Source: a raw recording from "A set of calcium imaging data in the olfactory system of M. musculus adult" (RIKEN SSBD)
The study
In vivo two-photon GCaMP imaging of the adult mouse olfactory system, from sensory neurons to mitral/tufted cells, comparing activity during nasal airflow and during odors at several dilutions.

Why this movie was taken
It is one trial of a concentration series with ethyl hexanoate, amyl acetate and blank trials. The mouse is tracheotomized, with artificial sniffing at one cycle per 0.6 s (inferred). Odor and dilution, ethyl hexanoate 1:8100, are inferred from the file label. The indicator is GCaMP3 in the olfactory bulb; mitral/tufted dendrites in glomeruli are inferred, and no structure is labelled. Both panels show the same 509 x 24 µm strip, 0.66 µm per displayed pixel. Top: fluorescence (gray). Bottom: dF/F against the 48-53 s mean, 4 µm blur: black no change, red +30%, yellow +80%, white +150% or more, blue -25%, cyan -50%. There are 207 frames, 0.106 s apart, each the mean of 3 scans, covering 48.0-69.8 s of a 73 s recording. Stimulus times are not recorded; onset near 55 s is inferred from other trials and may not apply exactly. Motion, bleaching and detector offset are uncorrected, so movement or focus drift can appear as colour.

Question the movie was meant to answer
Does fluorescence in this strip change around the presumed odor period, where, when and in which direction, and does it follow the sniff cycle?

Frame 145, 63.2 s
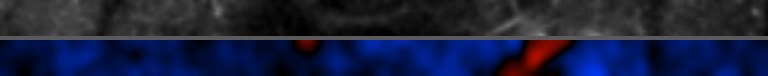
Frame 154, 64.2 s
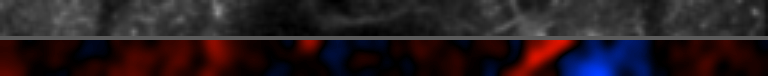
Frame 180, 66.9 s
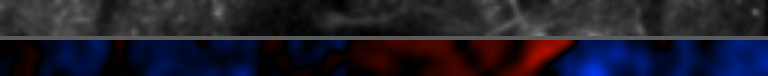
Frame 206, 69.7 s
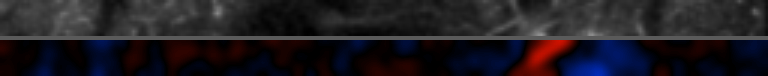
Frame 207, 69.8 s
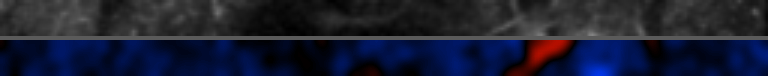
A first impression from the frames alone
The driven glomerulus stays below its starting level for at least 7 s with its airflow ripple cut to less than half. Seen in frames: the patch falls below rest by about 62.9 s and stays mostly low to 69.8 s, deepest at its brightest structure, while neighbours pulse around rest. Earlier notes measured a ripple less than half its former size and the same pattern after stronger odor but not in the blank. Established: strong activity can leave receptor adaptation, pump-driven afterhyperpolarization, lingering inhibition or acidification, and GCaMP fluorescence falls with acid pH. Inference: a 10% baseline loss with a ripple loss above 50% is not simple multiplicative dimming from pH, bleaching or dilution, so part of the airflow input to this glomerulus was probably lost. The resting fluorescence may then contain a tonic airflow-driven component that the after-effect exposes.

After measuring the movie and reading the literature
Some driven glomeruli go quiet after the odor
After about 6-7 seconds of strong odor response, two glomeruli in one mouse (each in both trials of its own odor) stayed dimmer than before and lost about half to four-fifths of their flicker with the airflow, but other strongly driven places in the same strip did not.

Airflow alone makes the glomeruli in this strip brighten and dim at 1.67 Hz. I asked whether the glomerulus driven by ethyl hexanoate loses level and ripple afterwards, and what that means.

What is untested comes first. These movies hold no sensory-axon signal, probe odor, stopped sniff or calcium-insensitive channel, so the cause is inferred. The one available test of the first reader's general idea, that the after-effect scales with prior drive, came out against it: there is no correlation over 45 place-trials.

The observation itself stands. The patch rises to +164%, crosses its starting level at 62.2 s and is still 17% below it at the end, or about 9% on average if detector offset is left in. Ripple falls to about half: 0.43 or 0.49 depending on window, the second with an interval reaching 0.60. Neighbours keep 0.95-1.00. Drift, averaging, gamma choice and clipping do not produce it.

It repeats in the main responding glomerulus in 4 of 4 odor trials. Ethyl hexanoate affects x 570-645 twice and spares x 125-235 twice. Amyl acetate affects x 125-235 twice (level 0.63-0.64, ripple 0.18-0.19), while x 570-645 ends at or above its start with ripple 1.43 and 0.94. The blank affects neither. This is one mouse with one trial per condition.

Several measurements go against a wider claim. The diagonal process at x 525-555 and the strip edge at x 2-18 are strongly driven in two trials each and do not fall below rest; ripple there is 0.79-1.29. So only 2 of 4 strongly driven places show the effect. At x 360-480, fluorescence undershoots after the blank, and after amyl acetate 1:8100 without a clear rise, with ripple falling nearly in proportion. Undershoot alone therefore does not mark prior drive. At x 60-100 the result is mixed: ripple 0.49 and 0.76 after amyl acetate, and level 0.86 after almost no mean drive by ethyl hexanoate 1:2700.

Uniform dimming cannot cut ripple several times more than level. But glomeruli suppressed during odor show the same disproportion, so it does not identify lost sensory input, and slow fluorescence decay makes a separate tonic component unnecessary.

Best explanation (inferred): a real, place-specific loss of pulsatile excitation, about 85%; mainly sensory-neuron adaptation, about 40%; local inhibition or hyperpolarization, about 35%. The nearest opened paper reports peripheral adaptation of odor responses after long odor. The joint loss of resting level and airflow ripple was not found in print, but the likely source paper could not be read.

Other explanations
Intraglomerular inhibition or mitral/tufted hyperpolarization with sensory input intact (about 35%). For: same level-versus-ripple relation as odor-period suppression (2.9-3.2 units of F per unit of ripple amplitude lost there, 3.1-4.9 in driven glomeruli afterwards); some driven places escape. Against: must last to the end of the recording and remove up to about 80% of ripple (more in the first seconds after Aa). Not separable here.

Nonlinear indicator at lower calcium (contributor, about 30%). GCaMP3 is supralinear (established), so ripple shrinks more than level; still needs a real calcium fall. Not tested.

Lingering lateral inhibition (under 10%). Against: x 670-740 is suppressed during odor yet recovers to 0.91-0.98 in the odor trials.

pH, bleaching or uniform dimming alone (about 5%). Against: ripple falls several times more than level. A heavily quenched active part on static background is not strictly excluded.

Focus shift or movement (under 3%). Against: shift at most 0.2 px in the main movie and the affected place switches with odor. The post-odor bright diagonal at x 525-555 remains unexplained.

Sniff stopped (excluded): neighbours keep rippling.

Averaging or excerpting: three-scan means damp 1.67 Hz by about 5% (calculated), equally before and after; gamma choice does not matter. The excerpt ends at 69.8 s, so full recovery is unseen, and one thin 24 um plane may sample different dendrites in different places.

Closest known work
NEAREST OPENED: PMC4585128 (passages): in mitral/tufted GCaMP2 mice a 30 s odor cut later glomerular odor responses to 70% at 1 min, recovered by 6 min, attributed to peripheral adaptation. Same: odor-driven loss in glomeruli, M/T indicator. Left as new: resting level and airflow ripple lost together, within seconds, after 6-7 s of odor, in 2 glomeruli.

PMC5951802 (passages): M/T glomerular responses habituate during a prolonged odor, probably from reduced peripheral input. Differs: during odor; passages read do not report a post-odor resting loss.

PMC13116878 (passages and abstract): resting glomerular calcium partly from airflow-evoked sensory spiking; no significant difference across room air, clean air and long odor (p = 0.13, minutes). Differs: no seconds-scale after-effect in passages read.

PMC7378796 (passages): sniff-locked GCaMP signals in sensory axons and M/T cells. Nothing on post-odor loss in passages returned.

PMC3578271 (passages): OFF and inhibited juxtaglomerular cells. PMC4219419 (opened, terms gave no match).

From memory, unchecked: post-stimulus silence of isolated mouse olfactory neurons; 'odor afterimage' work.

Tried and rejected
General rule 'after-effect follows drive': rejected, no correlation over 45 place-trials and 4 of 8 strongly driven place-trials escape.

Dose scaling: not testable. The two Ehx dilutions gave equal measured responses (+1.66 each, some clipping); deeper ripple loss at 1:2700 (0.27 versus 0.49) is one trial each.

Fixed 63-69.8 s window: replaced by a window from each trial's own odor end, because in Aa 1:2700 it included odor decay (ripple 0.33 became 0.20 peak-to-peak).

Maps: drop correlates with F0 (0.94), earlier ripple (0.88) and odor response (0.82) alike, so they choose no mechanism.

'A tonic airflow component is exposed': not needed. Measured fluorescence decay of 0.37-0.64 s (an upper bound on the indicator) predicts level-to-ripple ratios of 2.0-6.8 from purely pulsed or sinusoidal input; about 3-5 seen.

Blank as clean control for the whole strip: rejected, it shows onset responses at x 60-100 and 360-480.

